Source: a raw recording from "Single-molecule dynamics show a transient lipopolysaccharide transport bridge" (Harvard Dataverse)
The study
The authors image bacteria (inferred to be live Escherichia coli) with one dye-labelled subunit of the LPS transport machine (LptA, B, C, D or E), which carries LPS from inner to outer membrane. Some recordings follow induction of LptC variants or inhibition of LpxC, an LPS-synthesis enzyme, with controls.

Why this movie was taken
It is one of several untreated controls for LpxC inhibition, collected for tracking single molecules. Yellow to white: fluorescently labelled LptB, the cytoplasmic ATPase of the inner-membrane complex (identity inferred from strain numbers; tag and dye unknown). Blue: cell bodies from one inverted phase-contrast still taken about 24 s earlier and repeated in every frame, so it cannot show change and may be offset. TIRF lights only the cell side next to the coverslip. 150 frames, 0.10 s apart, 0 to 15.2 s, the start of a 51 s recording; no stimulus. Spot-rich 30.7 µm crop, 0.080 µm per pixel, smoothed, static background subtracted, fixed contrast; the brightest objects saturate. No bleach or drift correction. Spots may vanish by bleaching, blinking or leaving the lit zone; some may be dye on the glass.

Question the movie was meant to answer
Without inhibitor, how do individual LptB spots behave over time: do they move or stay in place, where, and how long are they visible?

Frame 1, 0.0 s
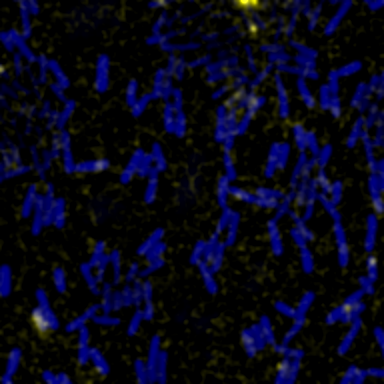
These are probably live *E. coli*, rod-shaped cells lying singly and in clusters, whose outer membrane depends on a steady supply of lipopolysaccharide (LPS). From other work, LptB forms a dimer on the cytoplasmic face of the inner membrane and hydrolyses ATP to drive LptF and LptG, which extract LPS from the membrane. LptC and a bridge of LptA then carry it across the periplasm to LptD and LptE in the outer membrane. An LptB joined to a complete bridge should be nearly immobile, because proteins of the *E. coli* outer membrane hardly diffuse (PMC11912417); LptB in an unbridged complex should wander in the inner membrane, and free cytosolic LptB should move too fast to form a sharp spot in 0.1 s. Without LpxC inhibition, LPS synthesis should be intact, so this control asks how LptB behaves with its substrate available.

At the start, only a few cells carry a distinct LptB signal. The brightest compact spot lies among the thin, dim cells at the upper edge; others mark one end of a lone rod and several clustered cells, so visible labelled molecules are sparse. Most cells show nothing above the grainy background, though they surely contain unlabelled, bleached or unlit LptB. The saturated object at the field's edge and the broad patch beside one rod are too bright or extended to assume single molecules; they may be aggregates or dye on glass. One frame cannot yet separate bound from mobile LptB.

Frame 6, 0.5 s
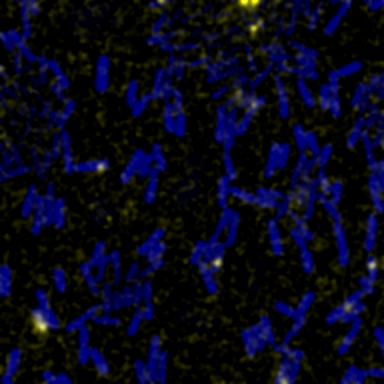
In one cell of the lower central cluster, a labelled LptB has become slow enough to track: its spot emerges between 0.2 and 0.3 s, shifts about 0.3 µm by 0.4 s and then pauses to 0.5 s. It may be a fast-moving LptB slowing as it joins LptF/G at the inner membrane, but a dye leaving a dark state or a complex entering the lit zone would look the same. Three or four frames cannot establish a completed bridge, since an unbridged membrane complex might move only a few tenths of a micrometre in that time.

LptB at the upper edge stays lit at one site, within about 0.1 µm, through all six frames. LptB near the lone rod's end and in the right-hand chain keeps returning near the same sites despite flicker. All three favour confinement over free roaming. LptB in the central chain is no longer visible, through bleaching or movement. The broad patch persists while its brightest part shifts back and forth, fitting several emitters or a wobbling aggregate better than one LptB.

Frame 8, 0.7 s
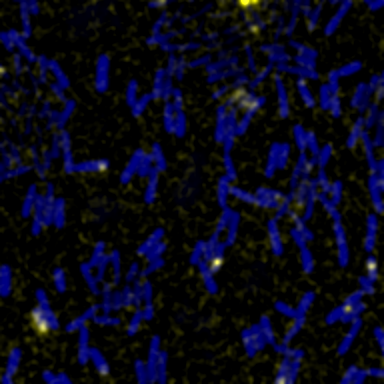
The LptB in the lower central cluster is behaving more like a held molecule than a wandering one. Since a first shift at about 0.4 s it has stayed within roughly 0.1 µm, whereas a membrane complex diffusing at a plausible 0.05 µm²/s would typically cover about 0.25 µm in 0.3 s. That fits LptB in a complex anchored by a bridge to the outer membrane, but one short track could still be a slow, unbridged complex. Its brightening at 0.7 s need not mean recruitment: dye fluctuation or a small shift toward the glass would suffice, although an LptB dimer could carry two dyes.

LptB near the lone rod's end and in the right-hand chain also holds its site, dimming at 0.6 s and recovering, and LptB at the upper edge keeps its place while weakening. In the cluster below the chain, a weaker LptB signal sharpens without travelling. A faint one near a rod's end at lower left has come and gone at nearly the same site since the first frames, so it too looks confined.

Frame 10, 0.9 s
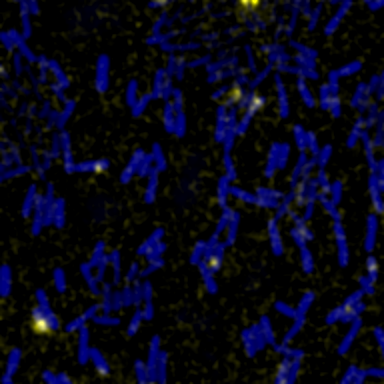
LptB in the lower central cluster now looks less firmly held than I suggested at 0.7 s: its spot has shifted about 0.25 µm in 0.2 s while dimming. LptB near the lone rod's end moves about 0.3 µm from the pole toward mid-cell over the same interval. Labelled LptB in the right-hand chain and the cluster below it keeps its place within roughly 0.1 µm, so stage drift does not explain the shifts. Steps this size fit LptB carried by an LptF/G complex wandering in the inner membrane, probably without a complete bridge or between bridged states. Position error on dim spots, or a second molecule appearing nearby, remains possible.

LptB in the right-hand chain brightens at 0.8 s and fades by 0.9 s without travelling, which reads as flicker at a confined site. In the upper central cluster, a blurred signal at 0.7 s becomes two separate spots by 0.9 s, suggesting at least two LptB molecules, though weak signal at 0.8 s makes their paths uncertain.

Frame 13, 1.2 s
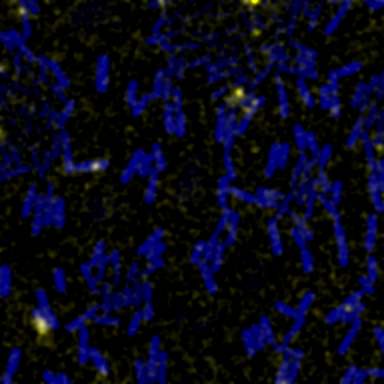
Labelled LptB is now splitting into sites that hold and sites that go silent. In the lower central cluster, its spot dims at 1.0 s, moves back by about 0.3 µm over the next two frames and is gone by 1.2 s, about 0.9 s after it emerged. It thus hovers inside a region a few tenths of a micrometre wide, which suits a complex restrained but not rigidly fixed, although position error grows as the spot dims. Bleaching or blinking is a likely cause of its loss; movement out of the lit zone, or LptB release into the cytosol, would look the same. LptB in the right-hand chain fades after 0.9 s, so visible time cannot be read as time spent in the complex.

LptB in the cluster below that chain stays within about 0.1 µm and ends sharp, and the faint signal near the lower-left rod's end also persists; both fit LptB held by a bridged complex. LptB in the lone rod pauses until 1.1 s, then shifts about 0.2 µm further toward mid-cell, which may be slow membrane diffusion. The upper central pair persists, supporting two emitters, though the brighter one lies at a cell's edge and could be dye on glass.

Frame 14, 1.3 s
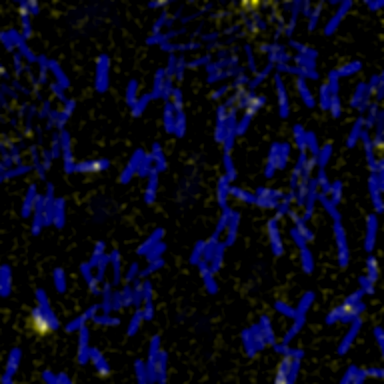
One labelled LptB in the upper central cluster most likely bleached or entered a dark state. The brighter of the pair, at the cell's edge, is sharp at 1.2 s and nearly gone at 1.3 s, with no comparable spot beside it. At 0.05 µm²/s a membrane complex covers only about 0.14 µm in 0.1 s, so wandering off is unlikely. LptB released into the cytosol would blur out just as abruptly, and dye on glass would bleach the same way. Its neighbour stays lit, which rules out a field-wide loss of focus or light and strengthens the case for two emitters.

LptB in the lone rod keeps its new position, so its travel is intermittent, as expected if a complex alternates between wandering and being held, though chance diffusion could do this. LptB in the cluster below the right-hand chain and near the lower-left rod's end also stays. A weak signal is visible again in the right-hand chain, which would favour blinking over bleaching there if it persists.

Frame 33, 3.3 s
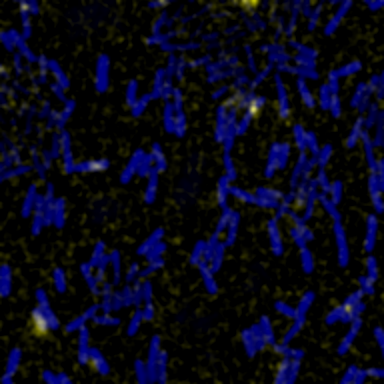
LptB near the lower-left rod's end shows the clearest travel so far. It holds until about 2.3 s, then passes through intermediate positions along the rod and settles about 1 µm inward by 2.8 s, where it stays, flickering, to 3.3 s. Because the path is visible almost frame by frame, one LptB leaving a held state, diffusing in the inner membrane and being caught again explains it better than a second molecule, though the bridge itself is unseen.

LptB in the lone rod now looks held: after its earlier steps toward mid-cell it stays within roughly 0.1 µm for two seconds, while a complex diffusing at 0.05 µm²/s would typically move about 0.45 µm along the cell axis. LptB in the cluster below the right-hand chain also returns to its site despite dimming, and a spot in the upper-left corner keeps its place from about 1.4 s.

In the upper central cluster, a spot returns beside its neighbour from 1.5 to 1.7 s, and the neighbour's signal alternates between sites about 0.5 µm apart. In the lower central cluster, LptB reappears for about 0.2 s near 2.4 s, close to its earlier site. Such returns favour blinking or replacement over permanent bleaching. The right-hand chain's signal lasts to about 1.7 s, then disappears.

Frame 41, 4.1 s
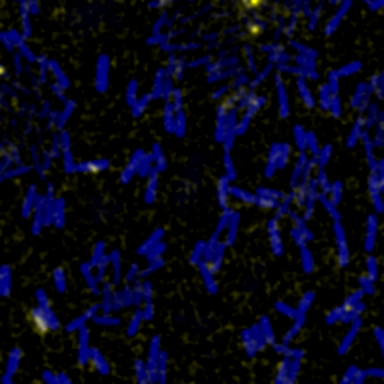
Labelled LptB in the lone rod stays nearly in place until 3.8 s, then shifts about 0.2 µm further toward mid-cell by 4.1 s. A step that small could be position error, movement within a loosely held complex, or brief release and slow diffusion in the inner membrane, so the anchored state I suggested at 3.3 s is plausible but not secure. LptB in the cluster below the right-hand chain dims and returns at the same site, now for about 4 s, and remains the strongest case for a bridge-held complex.

A sharp spot appears between 3.8 and 4.0 s among the thin, dim cells at the upper edge and stays put through 4.1 s. It lies within about 0.1 µm of the spot seen there from 0 to 0.7 s, so the site is being reused: the same LptB whose dye recovered, a new LptB docking on a fixed LptF/G, or stuck dye could each do this. Another spot at the right edge, near where signal flickered at 1.9 to 2.9 s, lasts from about 3.6 to 3.9 s. LptB near the lower-left rod's end keeps its inward site but dims after 3.7 s, and the upper central signal flickers and fades, probably through dye blinking or bleaching.

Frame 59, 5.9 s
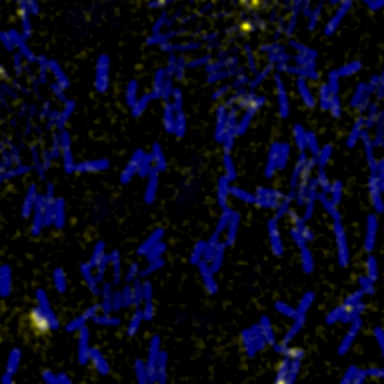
Labelled LptB at the upper edge switches from holding to travelling and back. It holds until about 4.7 s, crosses about 0.8 µm between 4.8 and 5.2 s in frame-to-frame steps of roughly 0.2 to 0.3 µm without losing its signal, then stays within about 0.05 µm to 5.9 s and shines brighter. The unbroken path makes one complex released and caught again likelier than replacement; the extra brightness could be movement toward the glass. This also argues against dye on glass.

In the lower central cluster, LptB travels as a freely diffusing, unbridged complex could: about 0.7 µm from 4.4 to 5.0 s in steps of 0.1 to 0.3 µm, or 1.2 µm counting its dim start at 4.1 s. A new spot in the bottom cluster, first seen at about 5.0 s, also drifts slowly across the cell ends.

Other LptB stays put. The cluster below the right-hand chain keeps its site for nearly 6 s, the inward site near the lower-left rod's end recovers and holds, and a spot in the central chain just below its head holds from 4.2 to 5.3 s. LptB in the lone rod drifts back about 0.6 µm toward its starting pole, so firm anchoring there looks less likely, and is gone by 5.3 s, probably bleached.

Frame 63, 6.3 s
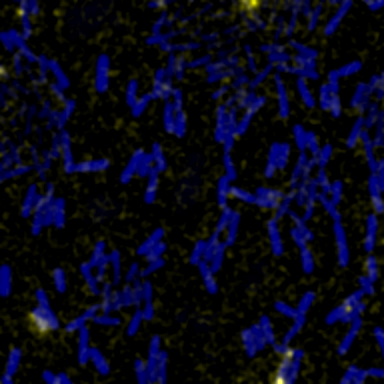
Labelled LptB at the upper edge goes dark in a single step: after holding its second site since about 5.2 s, its spot is sharp at 5.9 s and almost gone by 6.0 s, with no comparable spot nearby through 6.3 s. Loss of nearly all the signal at once fits one dye bleaching or blinking. Diffusion in the membrane would be too slow, but LptB released from LptF/G into the cytosol would blur out just as fast. The end of this track therefore does not time how long the complex stayed together. LptB at the inward site near the lower-left rod's end is lost just as abruptly after 6.0 s.

LptB in the cluster below the right-hand chain dims at 6.0 s and returns to the same site, now for more than 6 s, still consistent with bridge anchoring. In the bottom cluster, LptB shifts about 0.4 µm further across the cell ends by 6.3 s while dimming, continuing the way it has drifted since 5.3 s, as one slow, unbridged complex could. The upper central signal blurs and fades.

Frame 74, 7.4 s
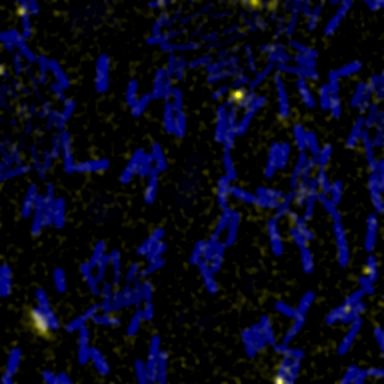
Labelled LptB in the bottom cluster keeps wandering slowly rather than settling: it drifts about 0.2 µm between 6.5 and 7.0 s and a further 0.2 µm by 7.2 s, always the same way along the cell ends, for about 1.2 µm since 5.3 s, then goes dark by 7.3 s. An unbridged LptF/G complex diffusing in the inner membrane fits best, though a chance run of steps in one direction or movement of the cell could add to it.

LptB in the right-hand chain, lit on and off near one site since 5.3 s, becomes steadier from 6.6 s and creeps about 0.6 µm along the cell by 7.4 s, so it too looks mobile rather than anchored.

In the cluster at the head of the central chain, a diffuse haze at 6.7 s thins by 7.0 s, and a sharp spot follows at 7.2 s, shifting roughly 0.25 µm by 7.4 s. LptB joining LptF/G at the inner membrane could do this. But the spot lies within about 0.2 µm of the one seen at 0.9 to 1.2 s, so a dye recovering at a used site, or a new LptB at a fixed LptF/G, is as likely. LptB in the cluster below the right-hand chain dims and returns in place, extending its hold beyond 7 s.

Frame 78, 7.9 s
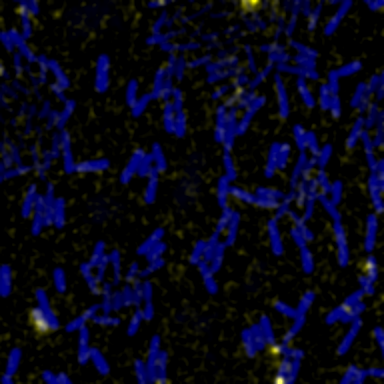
Labelled LptB in the bottom cluster is lit again after about 0.3 s of darkness. Its spot emerges at 7.5 s just beyond where the drifting LptB vanished at 7.2 s, about 0.4 µm further along the same line, sharpens by 7.7 s and shifts about 0.3 µm more. The simplest reading is one unbridged complex whose dye blinked while it kept diffusing, giving roughly 1.8 µm of net travel since 5.3 s; a second molecule docking there is possible, and dye stuck to glass is unlikely.

LptB at the head of the central chain stays within about 0.2 µm from 7.4 to 7.7 s, then loses its sharp signal by 7.8 s. Its total visible life is only about half a second, too short to tell a bridge-held complex from a slow one. Bleaching, blinking or release into the cytosol could end it; a weaker point about 0.3 µm away at 7.9 s may be the same LptB or a neighbour. Haze beside the spot remains after it goes dark, so it probably includes other LptB or out-of-focus signal.

LptB in the right-hand chain turns back about 0.4 µm toward its earlier position, as a confined but mobile complex would; below it, LptB keeps its site to almost 8 s.

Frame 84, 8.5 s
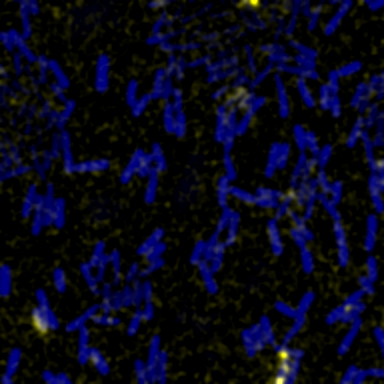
Labelled LptB just above the bottom cluster turns round, which favours diffusion over steady drift of the cell. Its spot dims and blurs at 8.1 s, brightens again at 8.2 s, and by 8.5 s lies about 0.8 µm back along the way it came. An unbridged LptF/G complex wandering in the inner membrane would do this. The displacement is large for 0.05 µm²/s, so it may diffuse faster or hand over to a second molecule. A further spot appears on the adjacent cell from 7.9 s and an older bright one persists at that cell's lower end, so several labelled LptB share this region and could be confused.

LptB in the right-hand chain instead stays within roughly 0.1 to 0.2 µm while fading from 8.2 s, and is gone by 8.5 s. Gradual loss could reflect two dyes in a dimer going dark or movement away from the glass. Near the lower-left rod's end, the inward site dark since 6.0 s lights again at 8.2 s, then the signal shifts further along the rod, which fits a blinking dye on an LptB that stayed nearby, or a replacement. LptB in the cluster below the right-hand chain remains in place beyond 8 s, still the best bridge-anchored candidate. Haze at the head of the central chain strengthens again, consistent with unresolved, mobile LptB.

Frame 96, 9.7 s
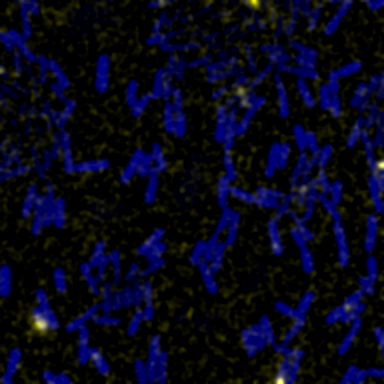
Labelled LptB in the lower central cluster is briefly held. Its site flashes at 8.6 s, is nearly dark at 8.7 to 8.8 s, then shows a sharp spot that stays within about 0.1 to 0.2 µm from 8.9 to 9.4 s and is gone by 9.5 s. A complex diffusing at 0.05 µm²/s would typically cover about 0.3 µm in that time, so docking onto a bridged LptF/G complex is plausible, but a blinking dye that then bleached would look the same. Where the central chain meets the right-hand cells, a spot as bright as many held ones lasts only one frame, at 8.6 s, so brightness alone does not mark a stable complex.

The LptB I saw travelling just above the bottom cluster now stops, staying nearly in place until it disappears by 9.1 s. A neighbour along the same cells stays within about 0.3 µm and disappears by 9.5 s, while a third persists. Separate losses suggest independent emitters bleaching, blinking or being released.

LptB in the cluster below the right-hand chain dims and recovers in place, extending its hold to almost 10 s. Near the lower-left rod's end, LptB settles at a second inward site from 8.6 s, and at the head of the central chain a dim spot has kept one site since about 7.9 s. A bright spot emerges at the right edge by 9.5 s, too recently to classify.

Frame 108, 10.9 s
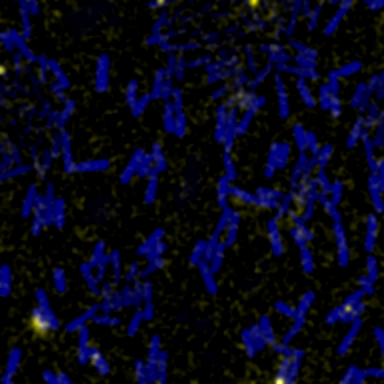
Labelled LptB again shows a long hold alongside brief, mobile appearances. In the cluster below the right-hand chain, its spot dims at 10.7 to 10.8 s and is sharp again at the same site by 10.9 s. Held there for almost 11 s, it is still best explained by a bridge-anchored complex, although serial replacement at one site or stuck dye would look similar. LptB in a short rod at lower left also stays within about 0.2 µm throughout, and a dim spot at the head of the central chain keeps its site until about 10.7 s.

By contrast, signal emerges by 10.1 s at the upper end of the bottom cluster and moves about 0.9 µm down the cell by 10.6 s, dimming until it is lost by 10.9 s. An unbridged complex could travel like this, but two spots are lit together at 10.1 and 10.2 s, so at least two LptB contribute and a handover is possible. In the lower central cluster, LptB is visible only from about 10.5 to 10.7 s, within about 0.2 µm of the spot that was held there near 9 s. That return suits a dye blinking on a fixed LptB, or a second LptB using the same LptF/G. The right-edge spot fades by about 10.2 s without clear travel, so bleaching, release or movement away from the glass remain possible.

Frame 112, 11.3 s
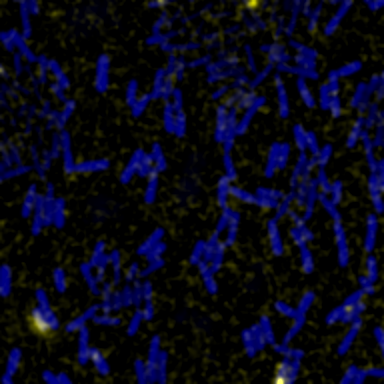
Labelled LptB shows little new movement in this 0.4 s, and the molecules that stay visible are the ones already held. In the cluster below the right-hand chain, LptB blurs and dims, most strongly at 11.2 s, then is visible again at the same site by 11.3 s. Its hold now exceeds 11 s, as expected for LptF/G anchored by a bridge, with serial replacement or stuck dye still possible. LptB in the short rod at lower left also keeps its place within about 0.1 µm, and its intensity only flickers, with no lasting loss.

Elsewhere, signal is too diffuse or brief to track. Haze among the crowded right-hand cells thins after 11.0 s, while haze at the head of the central chain weakens and partly returns at 11.2 s. These could be fast, unbound LptB or out-of-focus molecules, but neither gives evidence of docking.

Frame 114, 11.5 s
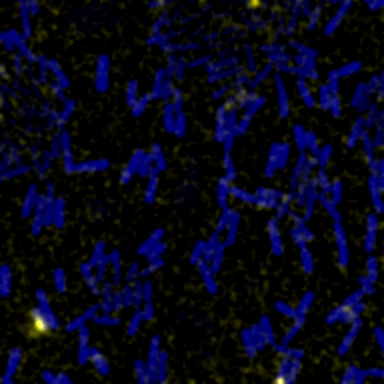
Labelled LptB at the followed sites stays held, and nothing clearly docks or travels in these 0.2 s. In the cluster below the right-hand chain, LptB is sharp at 11.4 s, then broader and dimmer at 11.5 s at nearly the same place. This is the flicker seen before and still fits a complex anchored by a bridge. LptB in the short rod at lower left remains visible within about 0.1 µm but dim.

The largest change is in the broad patch beside the lone lower-left rod, whose core brightens to saturation while its overall spread hardly changes. Most of it overlaps a small body lying against the rod, and its bright core has shifted and flared before, so it is probably several emitters or an aggregate attached there and wobbling in the lit zone, rather than LptB molecules newly gathering in the membrane. It should not be counted as LPS-transport behaviour.

Haze at the head of the central chain strengthens again without a trackable spot, consistent with mobile or out-of-focus LptB.

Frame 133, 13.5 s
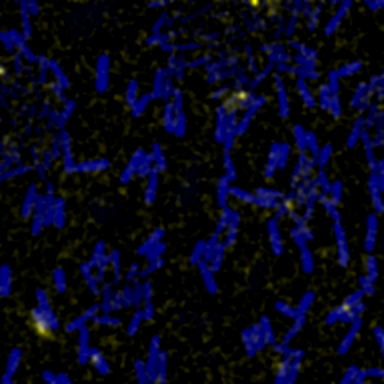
A labelled LptB is caught for nearly two seconds where the central chain meets the right-hand cells. Its spot, barely visible at 11.5 s, is sharp by 11.7 s and stays within about 0.1 µm to 12.5 s, then hops about 0.25 µm to a second place, shining brighter, and keeps it to 13.3 s. A complex diffusing at 0.05 µm²/s would typically cover over 0.5 µm in this time. Docking onto a bridge-held LptF/G with some play would explain this, though dye recovery, two neighbouring molecules or a slow, unbridged complex remain possible. By 13.5 s only a dim spot remains, about 0.3 µm away.

At the head of the central chain, LptB flashes for one frame at 11.6 s, and a bright spot appears at 12.9 s near the place used at 7.2 to 7.7 s. It dims and wanders about 0.4 to 0.5 µm to 13.3 s, then brightens again by 13.5 s. Haze there means more than one LptB could contribute.

LptB in the cluster below the right-hand chain and in the short lower-left rod flickers in place, holding since about 0 s and 8.6 s respectively. A saturating spot at the lower end of the bottom cluster, lit almost without a break since about 5.6 s, is lost within about 0.2 s near 12.5 s, as one bleaching dye or complex leaving the lit zone would be.

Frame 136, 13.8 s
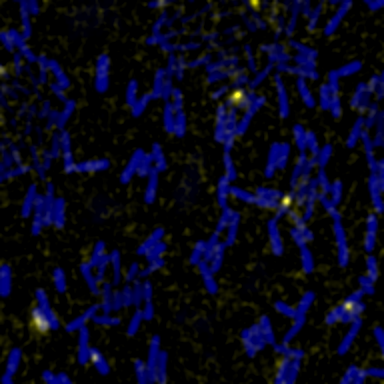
Three labelled LptB sites brighten strongly within 0.3 s while shifting only slightly, so these molecules look slow rather than firmly anchored. Where the central chain meets the right-hand cells, the dim spot stays put through 13.6 s, brightens at 13.7 s and lies about 0.35 to 0.4 µm away by 13.8 s. That brings it back to within about 0.2 µm of the places it held before 13.3 s, as a complex on a short excursion from a restrained position would do; a second molecule could also have taken over.

At the head of the central chain, the spot is saturated by 13.7 s and shifts about 0.4 µm. A complex diffusing at 0.05 µm²/s would typically cover about 0.25 µm in 0.3 s, so unbridged LptB–LptF/G could do this, but haze makes overlapping emitters equally plausible.

In the cluster below the right-hand chain, signal nearly doubles at 13.6 s and its centre moves about 0.2 µm. At 13.7 s it drops to its old brightness at its old place, then is bright again at 13.8 s. A second LptB arriving or recovering beside the long-held one, and blinking, fits this best. Its drop just as the other two sites brighten argues against a field-wide light change.

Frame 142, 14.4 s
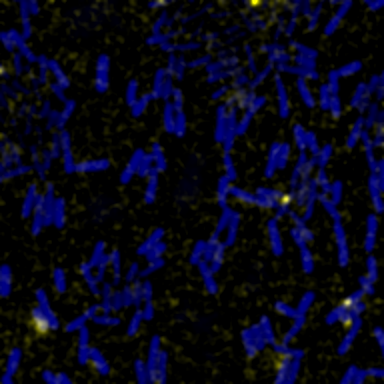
The long hold in the cluster below the right-hand chain ends. The brightened LptB signal stays to 13.9 s, about 0.3 µm from the old site, and by 14.1 s lies about 0.5 µm from that site, which is now dark after almost 14 s. The signal is dim at 14.1 s and bright again in its new place to 14.4 s. Bleaching of the long-held LptB while a brighter neighbour moves could produce this, as could one complex released from its bridge and caught nearby. Another spot, about 1.6 µm from the moved one at 14.4 s, shows a further emitter there, too new to classify.

Labelled LptB at the head of the central chain stops drifting before it goes dark. Its spot stays within about 0.15 µm from 13.8 to 14.2 s, dims at 14.2 s and is almost gone by 14.3 s, leaving only haze. Loss in place fits bleaching, blinking or release into the cytosol; the intermediate brightness could mean two dyes in a dimer or a switch partway through an exposure.

LptB at the junction of the central chain and the right-hand cells hops once, by about 0.25 µm at 13.9 s, then settles by 14.0 s within about 0.1 µm of the place it first held at 11.7 to 12.5 s. Return to one place favours a restrained complex over free diffusion. In the short lower-left rod, LptB drifts about 0.4 µm back toward the pole and fades.

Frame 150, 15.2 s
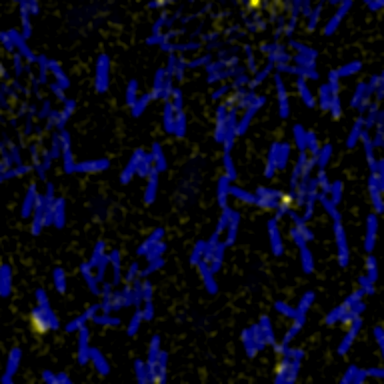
Labelled LptB at the junction of the central chain and the right-hand cells looks held: it flickers, dimming at 14.5 to 14.6, 14.8 and 15.1 s, but recovers each time within about 0.1 µm. A complex diffusing at 0.05 µm²/s would typically cover about 0.4 µm in these 0.8 s. Counting from 11.7 s, and despite its hops, it ends where it started after 3.5 s, so capture by a bridge-anchored LptF/G is plausible, though the bridge itself is unseen.

In the cluster below the right-hand chain, the two LptB signals behave independently. The one nearer the chain is bright to 14.5 s, dark at 14.6 to 14.7 s, faintly back at 14.8 to 14.9 s about 0.3 µm away, near where it lay at 13.9 s, then lost. Blinking with a small move, or another molecule, fits. The other keeps its site within about 0.1 µm to the end, sharpening at 14.8 s and then dimming.

In the bottom cluster, LptB signal alternates between sites about 1 µm apart, and both are lit together in several frames, so at least two LptB molecules contribute. Brief absences, here as before, cannot be read as release from the transport complex.

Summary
In other work, LptB hydrolyses ATP on the inner membrane's cytoplasmic face, driving LptF/G to extract LPS and pass it over an LptC–LptA bridge to LptD/E. A completed bridge should anchor LptB; unbridged complexes should diffuse, and cytosolic LptB should blur. Here sparse labelled LptB behaved in mixed ways throughout. In the cluster below the right-hand chain, signal flickered at one site from 0 to 13.9 s, with no more wander than position error (about 0.05 µm) until about 13.3 s; a brighter signal joined it at 13.6 s, and the site was dark by 14.1 s. In the lone rod, LptB stepped toward mid-cell, stayed nearly still from about 1.3 to 3.8 s, drifted back and vanished by 5.3 s. In the bottom cluster, LptB wandered about 1.8 µm from 5.3 to 7.9 s, probably as one molecule that blinked, then turned back. LptB near the lower-left rod's end moved about 1 µm between two held sites at 2.3–2.8 s. At the head of the central chain, bright spots returned within a few tenths of a micrometre at 0.9–1.2, 1.5–1.7, 7.2–7.7 and 12.9–14.3 s. LptB at the junction of the central chain and right-hand cells stayed within about 0.5 µm from 11.7 to 15.2 s and ended where it began. The cells showed no directional trend in LptB behaviour.

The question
Partly. Without inhibitor, some LptB spots stay within 0.1–0.2 µm for seconds, others shift by 0.3–2 µm, and a few do both. Nearly all lie on cells: about 96% of clear spots, outside the broad patch and the top edge, fall on the 31% of the field covered by cell bodies, so dye on bare glass is a minor contributor. No preference for poles or mid-cell was evident, but it was not measured; the offset still image and crowding limit this. Visible times run from one frame to several seconds, and one site lasted about 14 s. The frames at 0.0, 1.3, 7.4 and 11.3 s show that site; 4.4–5.0 s and 5.3–7.9 s show travel; 14.0–15.2 s shows a held spot. Blinking and bleaching mean these are not binding times. Bridges are unseen. On-cell sites lit in most frames of 15 s also occur in another untreated movie and in one LpxC-inhibited movie, so persistence alone does not prove an intact bridge; any inhibitor effect needs tracking across the matched movies.

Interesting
First, one LptB may switch between held and mobile states. At the upper edge, a spot held from 4.0 to about 4.7 s, crossed about 0.8 µm by 5.2 s in visible steps, then held until 5.9 s; the lower-left spot did much the same at 2.3–2.8 s. This could be bridge release and recapture, or caging by something else. Confidence in the movement is moderate to high, in the cause low; LptB and LptD in two colours, with sparse labelling, would test it.

Second, signal kept returning to fixed sites: for about 14 s below the right-hand chain, and after dark gaps at the upper edge, the lower-left rod, the lower central cluster and the head of the central chain. It could be blinking dye on durable complexes, LptB exchanging on a fixed LptF/G, or dye stuck to cells. Confidence in the returns is high, in their cause low. Intermittent illumination, an unlabelled strain and LptA depletion would separate these.

Third, several spots brightened as they made small shifts: at the upper edge by 5.2 s, at the central–right junction by 12.9 s, and below the right-hand chain at 13.6 s. A second overlapping LptB or movement toward the glass explains a shift with brightening more easily than a second dye in one fixed dimer, though that remains possible. Confidence is low; step-counting on raw intensities at lower and higher labelling fractions would test it.

